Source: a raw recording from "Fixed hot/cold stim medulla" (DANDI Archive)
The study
The authors image live larval zebrafish by two-photon microscopy while the water flowing past is warmed and cooled, to study how medulla neurons represent hot and cold.

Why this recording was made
It is one of many. Optical planes were recorded one after another, each during its own run of the same temperature sequence; this is plane index 9 of fish 72 (5 days old, nac -/-; Elavl3-H2B:GCaMP6s). It was not chosen for what it shows and may be uneventful. The plane was aimed at the medulla, but neighbouring regions may be included. GCaMP6s sits in neuronal nuclei: each small spot is a nucleus, brighter when its neuron is active. One grey panel, 0-1068 s, 171 frames; each averages 15 raw frames (6.3 s), so brief events are blurred. Pixels 0.893 µm; light smoothing, fixed contrast, no motion or bleaching correction; focus may drift and speckle is noise. The picture may be rotated or mirrored. Approximate water temperature: about 25 °C at start; cools 31-79 s (to 19.7); warms 79-107 s, 138-164 s and 196-216 s (to 32.6); cools 315-417 s (to 19.6); warms 499-543 s (24.4) and 628-664 s (31.4); cools 736-812 s (25.7) and 870-922 s (19.4); warms 971-1011 s (28.0); cools 1026-1053 s (25.8); warms to 28.9 at the end.
Question for this recording: does the brightness of any nuclei change with water temperature, and if so where and when?

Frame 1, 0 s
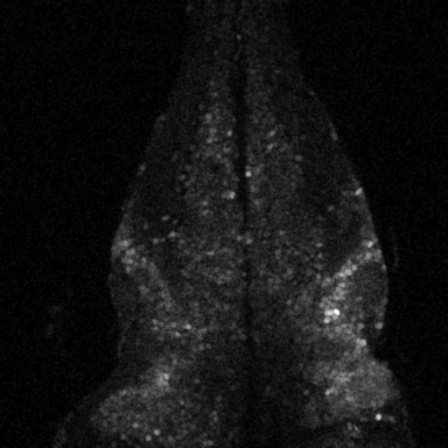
This plane cuts through the hindbrain of a 5-day-old larval zebrafish. The two halves of the medulla flank a dark midline and taper toward one end, probably the caudal end leading to the spinal cord, while the broad end probably reaches rostral hindbrain and perhaps midbrain. Neuronal nuclei appear as spots, and the dim lateral zones between them are probably neuropil, where axons and dendrites meet without nuclei to carry the sensor.

In larval zebrafish, sensory neurons of the trigeminal ganglion detect temperature at the head and send axons into the hindbrain. Medulla neurons there can transform this input into signals for heating, cooling or absolute temperature, which help set swimming. Calcium entering with spikes reaches the nucleus and brightens GCaMP6s, with a lag and a decay of seconds. The heating and cooling sequence will test which neurons follow temperature.

Now, at about 25 °C and before the first cooling, most medullary nuclei are dim. Brighter nuclei form oblique lateral bands on both sides, with a small, very bright cluster in only one band. That asymmetry may reflect ongoing activity, uneven expression or a tilted plane; one frame cannot separate these, so it serves as the baseline.

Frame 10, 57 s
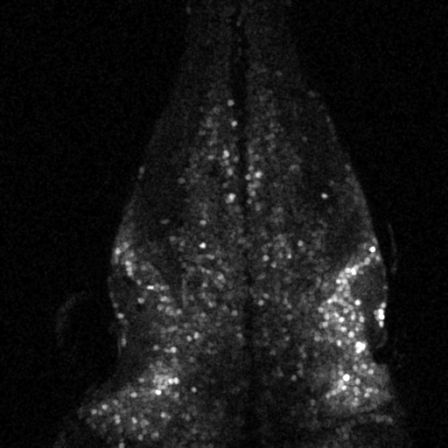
Cooling appears to recruit a broad set of hindbrain neurons. From 13 to 25 s, before the water cools, most nuclei change little, although some in the stronger lateral band, and a small cluster just outside it, are already bright or brightening. Cooling starts at 31 s; by 38 s the rise is modest, but by 50 s many nuclei in both lateral bands and both rostral lobes (perhaps cerebellum) are bright, nearly twice as many as at 25 s, and they remain so at 57 s. Scattered medial nuclei also brighten. Cold-driven trigeminal input probably contributes, with the delay reflecting gradual cooling and slow nuclear calcium.

The outer cluster, separated from the brain by a dark gap, may be a cranial ganglion, but its early signal argues against cooling as its only drive. The optical plane shifts in depth between 0 and 13 s and then slides back as the water cools, so depth and temperature change together. Near 38 s it is again close to its starting depth, yet more nuclei are bright than at 0 s, so recruitment is at least partly real. Arousal or movement could also contribute; rewarming will test whether the response follows temperature.

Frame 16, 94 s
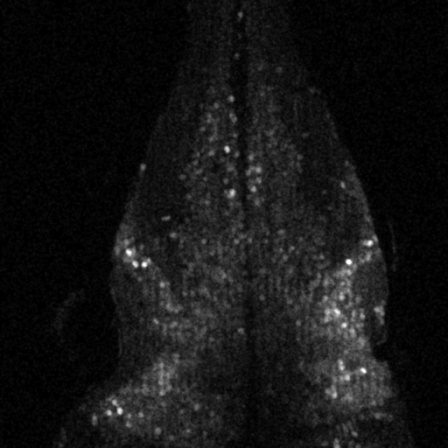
Hindbrain neurons driven by cooling keep joining until the water is nearly at its coldest, then fall back quickly as it rewarms. From 57 to 75 s, nuclei already active in the lateral bands and rostral lobes brighten further, and many medial nuclei on both sides join them. At 82 s, just after warming begins at 79 s, most are dimmer, and by 94 s few stand out. The outer cluster dims too, so cold probably contributes to its activity despite its early start.

The decline begins while the water is still cold, so many of these neurons probably signal falling temperature or its recent change rather than cold itself; adaptation or inhibition recruited by warming could also contribute. A few nuclei in the weaker band and its adjoining rostral lobe are conspicuous at 94 s, possibly early heating responses. The tissue has shifted and blurred by then, so movement or a depth change may exaggerate the loss and reveal different nuclei. Later temperature steps should separate these.

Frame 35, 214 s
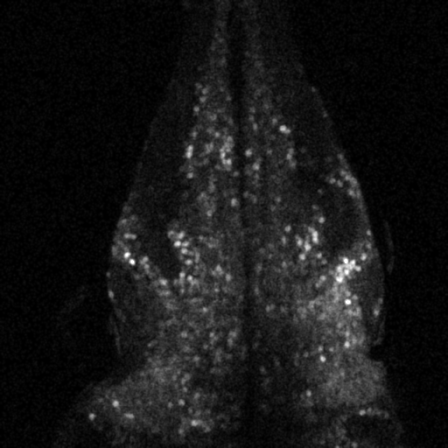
Warming now recruits medullary neurons in two bursts. At about 107 s, as the first rewarming ends near 24.7 °C, nuclei bordering the lateral neuropil, many medial ones and those at the outer ends of both bands brighten together, then largely dim by 113-119 s. Most medullary nuclei stay dim through the middle warming step. By 214 s, near the end of the third rise and close to 32 °C, a stronger burst engages medial medullary columns, clusters bordering the lateral neuropil and the outer part of the bands on both sides. The rostral lobes, strongly engaged by cooling, join only sparsely, so this is not simply the cold population again. The first burst came in mild water, so heating, rather than absolute heat, is probably sufficient.

A few nuclei at the weaker band's outer end are bright at 94-107, 150-157 and 207-214 s, all during warming, but dim at 132-138 and 176-195 s, supporting a heating-responsive subset. The plane is at nearly the same depth at 138, 151 and 207 s, so this change is not just drift.

Activity also arises without a temperature step: at 125-132 s, in steady water, the stronger band's core and its outer cluster brighten briefly. Heat-evoked swimming or arousal could likewise drive the bursts.

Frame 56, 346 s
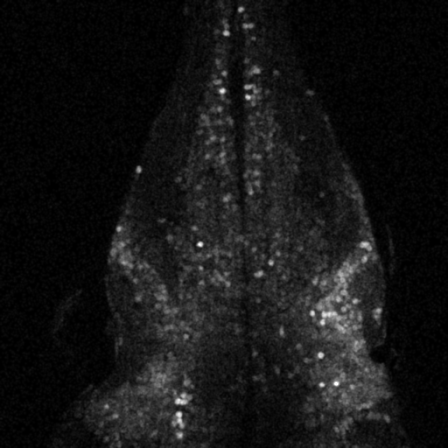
Most heat-recruited medullary neurons do not stay active in hot water. The burst peaks at 220 s, the caudal columns are already dimmer at 226 s, and the clusters bordering the neuropil fade by 238 s on one side and by about 270 s on the other. The plane drifts afterwards but passes back through its 220 s depth near 257 s, when these nuclei are still dim, so the loss is real. This favours heating, adaptation or brief arousal over absolute heat. As the medulla quiets, nuclei of the rostral lobe beside the weaker band and a neighbouring chain become active from 226 to about 251 s, a late hot response or spontaneous activity. A few nuclei at the outer ends of both bands are dim by 263 s but bright again at 295-314 s at almost the same depth, so they do not simply follow heating or sustained heat.

Cooling from 315 s then engages a different set. Caudal medullary nuclei in paired columns beside the midline begin brightening by about 320-327 s and are clear at 346 s, along with nuclei at the medial edge of the stronger band. The water is still near 28 °C, favouring falling temperature over cold as the trigger; swimming could also contribute. The plane slides steadily during this cooling, and at similar depths in the first cooling these caudal columns were dim, so depth alone does not explain them.

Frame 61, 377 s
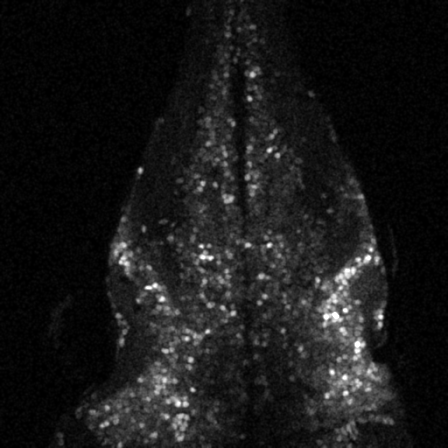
Continued cooling now re-engages the broad hindbrain population seen in the first cooling. From 358 s, nuclei in both oblique bands and rostral lobes brighten, joined by medial nuclei on both sides, and many strengthen through 377 s. The outer cluster beside the stronger band brightens again, and a similar row appears outside the other band, consistent with paired cranial ganglia, perhaps carrying cold-related input.

The water falls only from about 26.6 to 24.4 °C, ending close to its starting temperature. This weakens my suggestion that broad recruitment needs colder water: these neurons more likely respond to falling temperature, integrated over tens of seconds or relative to recent heat. Arousal remains possible.

The most caudal columns and some bright rostral nuclei fade by 364 s, so early responders may adapt. The plane slides in depth throughout the early part of this cooling, from about 320 to 364 s, which probably swaps some nuclei. It then nearly steadies, and the number of bright nuclei still rises by more than half from 364 to 377 s, which supports real recruitment.

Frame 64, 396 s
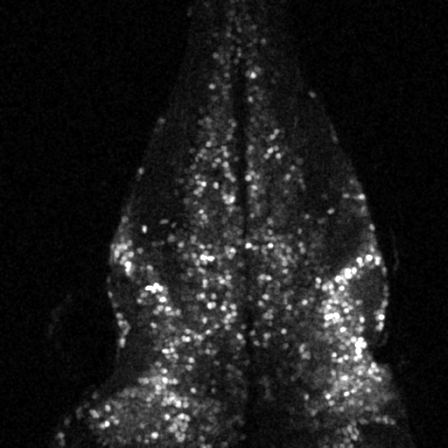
Cooling-responsive neurons keep accumulating as the water falls, by interpolation, from about 25 to 22 °C. Nuclei already bright at 377 s in both oblique bands and rostral lobes mostly stay bright or strengthen, while many dimmer medial nuclei on both sides of the midline rise gradually through 390 and 396 s. More caudal medullary nuclei brighten too, especially on the side with the weaker band. Most landmark nuclei stay in place, so much of this is real recruitment, though a small depth change may reveal a few others.

Medial neurons again join after the lateral bands are strongly engaged, as in the first cooling. They may integrate cooling for longer, receive input relayed from lateral neurons, or have a lower temperature threshold, so colder water may still matter for this subset. Slow nuclear calcium would also build up under constant drive, and arousal could contribute. The cold hold after 417 s should help separate responses to cooling from responses to cold.

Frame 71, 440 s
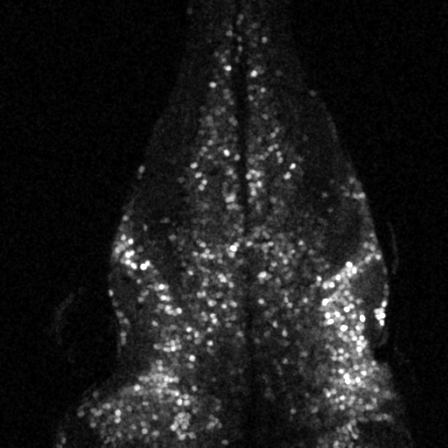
The medial neurons begin to lose activity soon after cooling stops, while many lateral and rostral neurons stay active in cold water. Medial nuclei on both sides of the midline hold their brightness through 415 s, near the end of cooling at 417 s, then dim progressively from 427 to 440 s with the water near 19.5 °C, giving up roughly a third of the rise that cooling produced. This partial loss fits neurons that respond to falling temperature or adapt; the larger part that remains could still reflect cold itself, so colder water may yet matter for this subset.

Many nuclei in both oblique bands and the rostral lobes are still bright at 440 s, some 23 s into the hold. In the first cooling these regions dimmed soon after rewarming began, so some may signal cold itself and be shut off by warming; slow adaptation remains possible. A few caudal nuclei and one beside the midline also stay bright or strengthen.

The paired outer clusters change in opposite directions. The plane's depth is unusually steady from 377 to 433 s, so this may be a real difference between the two sides, although a slight tilt cannot be excluded. The rest of the hold will test persistence.

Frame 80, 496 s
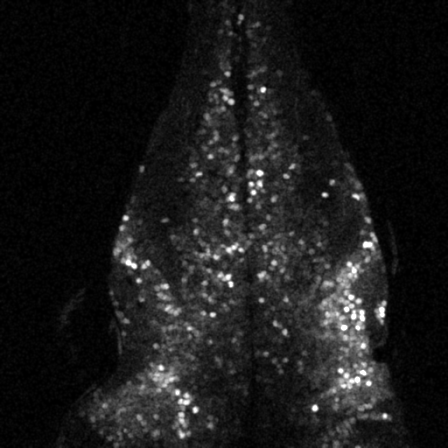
During the cold hold, a large part of the cooling-recruited activity persists. With the water at 18.5-19.4 °C, medial nuclei, the weaker band and the rostral lobes dim further until about 452 s, but the decline then levels off. Near 465-477 s the stronger band, a rostral cluster and some medial nuclei brighten again before settling. By 490 s, more than 70 s after cooling ended, medial regions keep a little under half of their cooling-evoked rise and the stronger band about three quarters. Bright nuclei remain several times as numerous as before cooling. Adaptation can explain the early loss, but the plateau suggests that many of these neurons carry a sustained cold signal or adapt very slowly.

The outer part of the stronger band and the adjacent outer cluster are especially persistent; both were already active before any cooling, so temperature-independent firing may contribute. Nuclei at the weaker band's outer end, earlier bright during warming, are also bright throughout, which weakens the idea that they signal heating alone.

Some caudal nuclei beside the midline, two in the lateral neuropil and a pair at the stronger band's outer end become conspicuous from about 459-477 s. These could be late cold responses or spontaneous activity, although the plane drifts slowly back during the hold and may reveal some. Rewarming at 499 s will test the persistent set.

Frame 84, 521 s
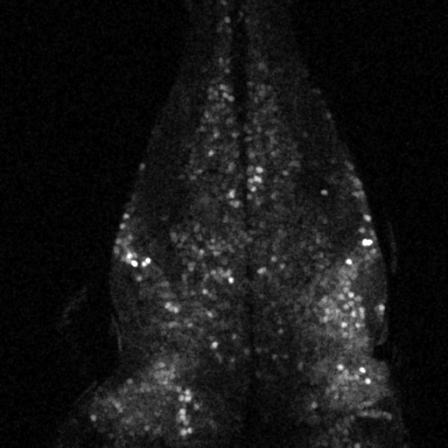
Rewarming shuts down much of the activity that had outlasted the cold hold. Nuclei change little by 503 s, just after warming starts at 499 s, then dim from 509 to 521 s: the compact group in the stronger oblique band, the rostral cluster on that side, the adjacent outer cluster, and many medial nuclei on both sides. The number of bright nuclei falls by more than a third between 503 and 515 s, after changing little through the last part of the hold. The water is still only about 20-22 °C, so loss of cold drive or inhibition recruited by warming fits better than adaptation alone, and temperature-independent firing looks less likely for the nuclei that dimmed. Similar rapid dimming followed the first rewarming. The plane also slides markedly in depth from 509 to 521 s, so not every lost nucleus has necessarily fallen silent.

At the outer ends of both bands, a few nuclei stay bright. They had been bright for tens of seconds in steady cold, so they do not show a heating response here; what sets them apart is that warming does not silence them. One medial rostral nucleus newly stands out at 521 s, and a short rostral column beside the weaker band persists.

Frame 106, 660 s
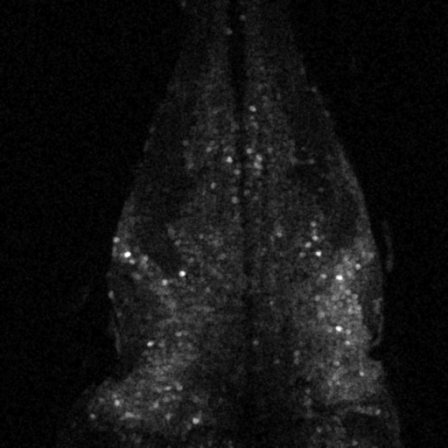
Warming first triggers a brief medullary burst, then leaves the hindbrain quiet. At 534-540 s, near 23-24 °C, nuclei bordering the lateral neuropil, many medial ones and the weaker band's outer half brighten together; most are dim by 547 s. A similar burst came at 107 s, late in the first rewarming, so heating in still-mild water probably recruits this set, although nuclei are smeared at 534 s and movement or arousal could drive it.

At the intermediate hold (about 25 °C) few nuclei are bright. The plane has moved in depth, but at 616 s a view close to that at 515-521 s still lacks most of the bright medial nuclei, the rostral cluster beside the weaker band and the trio in the opposite lobe, so their loss is largely real. The stronger band's compact group remains moderately bright, suggesting ongoing temperature-independent activity or high baseline fluorescence.

Nuclei at the weaker band's outer end fade early in the hold and creep up from about 590 s as the plane drifts back. They brighten further at 635-647 s, after warming resumes at 628 s. This is modest support for a heating response, since depth changes with them. At 660 s, near 31 °C, a small cluster bordering the neuropil stands out. Recruitment is sparser than at 214 s, perhaps because of adaptation, slightly cooler water or less arousal.

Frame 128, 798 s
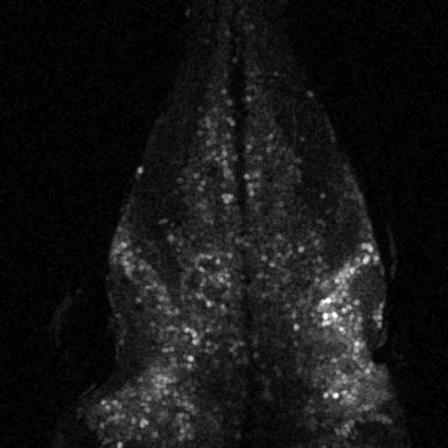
Cooling again recruits neurons across the hindbrain, but more sparsely and in water that is still warm. At the 31.4 °C hold, the bright nuclei at the weaker band's outer end dim by 685 s and the cluster bordering the neuropil fades, while the depth stays steady. This supports signalling of heating, or adaptation, rather than sustained heat.

Cooling starts at 736 s. Nuclei in the stronger band brighten by 754 s, and its outer pair appears briefly at 773 s. By 798 s its medial group is intense, and some rostral-lobe and medial nuclei have joined. The water is then near 27 °C, so falling temperature alone can recruit part of this network. Yet the number of bright nuclei is less than half that near the end of the first cooling, and medial nuclei respond weakly, so colder water or faster cooling probably adds to the drive.

A rostral chain opposite the stronger band and some caudal medullary nuclei are already bright at 729 s, before cooling. The depth hardly changes from 716 to 735 s, so spontaneous activity or arousal fits best. The plane then slides in depth mainly from 741 to 785 s, exchanging some nuclei; brightening after 785 s, in a steadier view, is more secure.

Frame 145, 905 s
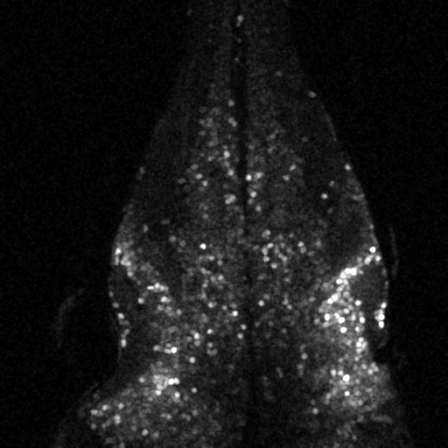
Cooling-responsive neurons quiet down when the temperature stops falling in mild water, then return in force as it falls again. After cooling ends at 812 s, many medial and rostral-lobe nuclei are still bright at 817 s, dimmer by 836 s and mostly faint by 854 s, while the water drifts from 25.7 to about 24.5 °C. No warming occurs, so warming-driven inhibition is not needed to silence them; adaptation, sensitivity to the rate of cooling, or too little cold to sustain them fits better. The stronger band stays moderately active. The depth is nearly constant to 836 s, so the early loss is real; later drift to 861 s exaggerates it. Meanwhile nuclei at the weaker band's outer end are bright from 817 to 842 s, with no warming, so they are not exclusive heating detectors.

Cooling resumes at 870 s. By 886 s the stronger band and medial nuclei brighten, and by 905 s, near 21 °C, both bands, both rostral lobes and medial clusters on both sides are strongly active. Landmark nuclei stay in place from 867 s, supporting real recruitment. Both outer clusters are bright, strengthening the idea of paired cooling-responsive ganglia, though the one beside the stronger band was already rising at 867 s. This cooling is both faster and colder than the last, so either could explain the stronger response; arousal could add to it.

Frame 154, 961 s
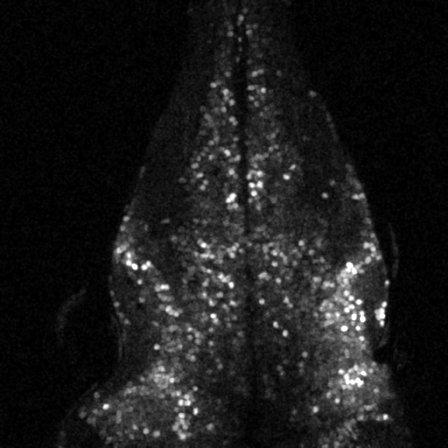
Neurons recruited by cooling peak around the end of the temperature fall and then partly decline in the cold hold, while a caudal set becomes more active. From 905 to 924 s many more medial nuclei brighten on both sides. They are still bright at 930 s, just after cooling stops at 922 s, but weaker by 942 s with the water near 19 °C. About two thirds of the bright nuclei remain at 942 s, and their number does not fall further by 955 s. As after 417 s, the early loss fits adaptation or a response to falling temperature, but the remainder fits sustained cold. Much of the stronger band and its outer cluster stay active, but the opposite cluster fades while the depth is steady.

Nuclei at the weaker band's outer end are bright from 930 s throughout this hold, again without warming.

By 955-961 s, caudal medullary nuclei beside the midline, a compact group in each rostral lobe and two rostral nuclei near the midline are bright. The same caudal group, about five nuclei on one side of the midline and a brighter pair on the other, strengthened late in the previous hold, so a delayed cold response is plausible, perhaps linked to swimming or arousal. The plane drifts slowly back in both holds, which may help reveal them.

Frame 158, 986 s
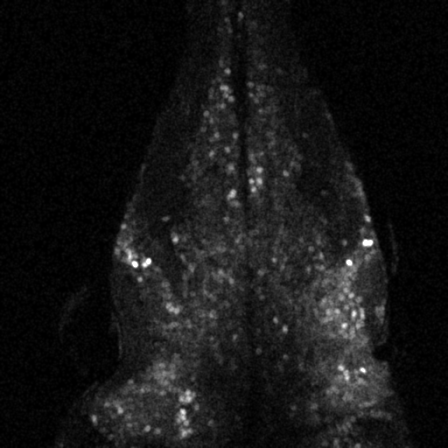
Rewarming abruptly silences cold-linked activity and spares a small set at the bands' outer ends. At 967 s, still in steady cold and with little depth change, much of the hindbrain brightens again, including the rostral groups and the late caudal nuclei, so activity can surge without a temperature step. Nuclei then dim progressively from 974 s, just after warming begins at 971 s. By 986 s, near 20-22 °C by interpolation, many medial nuclei, much of the stronger band and its outer cluster are far dimmer. As at 499 s, loss of cold drive or warming-recruited inhibition fits this abrupt fall better than adaptation alone.

The late caudal columns and the rostral group beside the stronger band also dim, making a delayed cold response likelier than purely spontaneous firing, although a rostral group opposite persists.

A pair of nuclei at the stronger band's outer end, faint at 967-974 s, brightens by 980-986 s, while a few at the weaker band's outer end remain bright as they were in the cold hold. The pair was also bright in steady cold from about 465 s, briefly during cooling at 773 s, and at 836 s without warming, so it is not a specific heating detector. The plane slides in depth from 974 s, exaggerating the general loss and perhaps revealing the pair.

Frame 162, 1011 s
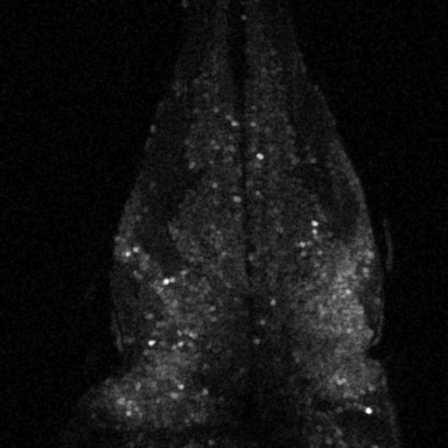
Rapid warming briefly recruits a broader medullary set beyond the few nuclei already active at the bands' outer ends. At 993 s, with the water probably near only 24 °C, nuclei bordering the lateral neuropil and many medial ones brighten on both sides, while those at the weaker band's outer end stay intense. Comparable bursts came at 107 and 534-540 s, in each earlier rewarming from cold and at a similar temperature, and the strongest came at 214-220 s in hot water. This recurrence favours heating over absolute heat as the trigger. Nuclei are smeared at 993 s and the plane is sliding fast in depth; swimming or arousal could have driven the burst, and the shift could have brought some of these nuclei into view.

By 999 s most of this set is dim although warming continues to 1011 s, as expected for a brief response. The rostral groups and the stronger band's bright outer pair vanish together as the depth changes, so their loss cannot be read as silencing. A small cluster bordering the neuropil beside the stronger band is visible from 999 to 1011 s, much as at 660 s, making a heating-linked subset there likelier, though continuing drift prevents tracking individual nuclei.

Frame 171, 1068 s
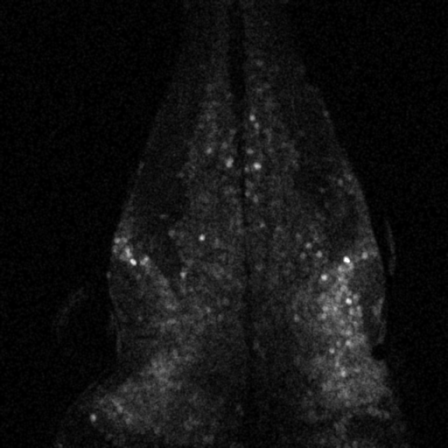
The small, warm cooling step recruits very little of the cooling network. As warming gives way to a hold near 28 °C, the cluster bordering the neuropil fades between 1011 and 1030 s while the depth is steady, consistent with signalling heating rather than sustained heat. Cooling starts at 1026 s; the stronger band's compact group brightens by 1043 s, but only to about the level it reached at 132 s in steady water, so this may not be a cooling response. Medial and rostral nuclei hardly join. A drop of only about 2 °C, ending near 26 °C, may be too brief or too warm for neurons that integrate falling temperature or need cold. The group dims by 1055 s, just after warming resumes.

By 1068 s, nuclei at the outer ends of both bands brighten, as in several earlier warmings, though they were also bright in both long cold holds. Caudal nuclei beside the midline also stand out from 1043 s onward, with no clear temperature link.

The depth drifts from about 1037 s, changing the bands' outlines, so some nuclei were exchanged rather than switched on. Across the recording, the large cooling response recurs at matched depths and is secure; brief medullary bursts during warming also recur, but a separate population dedicated to heating is less certain.

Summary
Temperature-sensing trigeminal neurons probably supply the hindbrain, where neurons appear to combine recent temperature change with cold itself. Cooling recruited the larger population. In the first cooling (31-79 s), second (315-417 s) and fourth (870-922 s), all ending below 20 °C, the lateral bands, rostral lobes and medial nuclei brightened, the medial nuclei often later. Bright nuclei rose from roughly 30-50 to about 160-245. The third cooling (736-812 s, ending at 25.7 °C) reached only about 70, and the small final one (1026-1053 s) added almost none. In the second, caudal columns and the stronger band's medial edge came first. After the fall stopped in cold water, medial activity dropped, by about half in the second cooling, and then levelled off; the stronger band kept most of its rise. Rewarming quickly ended much of this activity (82-94, 509-521, 974-986 s). Warming also evoked brief medullary bursts at the neuropil border, the medial columns and the bands' outer ends (107, 214-220, 534-540, 993 s).

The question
Largely answered for cooling. Many nuclei in both bands, the rostral lobes and medial hindbrain brighten with cooling: see 50-75, 377-415 and 905-930 s, more weakly 798 s. The optical plane slides in depth with nearly every temperature change and relaxes during holds, which can mimic responses to change. At matched depth, however, cold holds show about three times as many bright nuclei as mild holds (about 164 against 53), and separate runs at two other depths in this fish, and one in another larva, show the same recruitment. Some responses follow falling temperature, since recruitment began in warm water and faded at 817-836 s without warming; persistence at 452-496 s supports sustained cold signalling or slow adaptation. Warming bursts recur, also in a neighbouring plane. Nuclei at the bands' outer ends are bright in warming but also in both cold holds and at 295-314 and 817-842 s, so they are not clearly heating-selective. Sustained heat signalling is weakly supported. Swimming was not measured.

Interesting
1. The same caudal nuclei beside the midline strengthened late in both long cold holds (about 465-496 s and 955-967 s), although more caudal columns brightened early in the second cooling. They may carry a delayed cold or swimming-related signal. Confidence is moderate that the activity recurs, low for its meaning; record tail movement or motor nerve output, with depth tracking.

2. Rewarming from cold dimmed persistent neurons at about 20-22 °C and then, near 23-25 °C, set off a brief burst in other medullary neurons, three times out of three. Warming may recruit inhibition and excite a heating pathway, or trigger a swim. I am fairly confident of the timing, not the mechanism, because the plane moves fastest then. Silence inhibitory neurons, or compare rewarming rates during volumetric imaging with tail recording.

3. Paired outer clusters, apparently outside the brain, brightened during cooling (377 and 905 s), but one was also active before the first cooling and at 132 s in steady water, and the two diverged in the cold holds. They may be cranial ganglia carrying cold-related input; confidence is moderate for cooling sensitivity, low for identity. Label sensory ganglia, image in three dimensions, then ablate them and retest hindbrain responses.

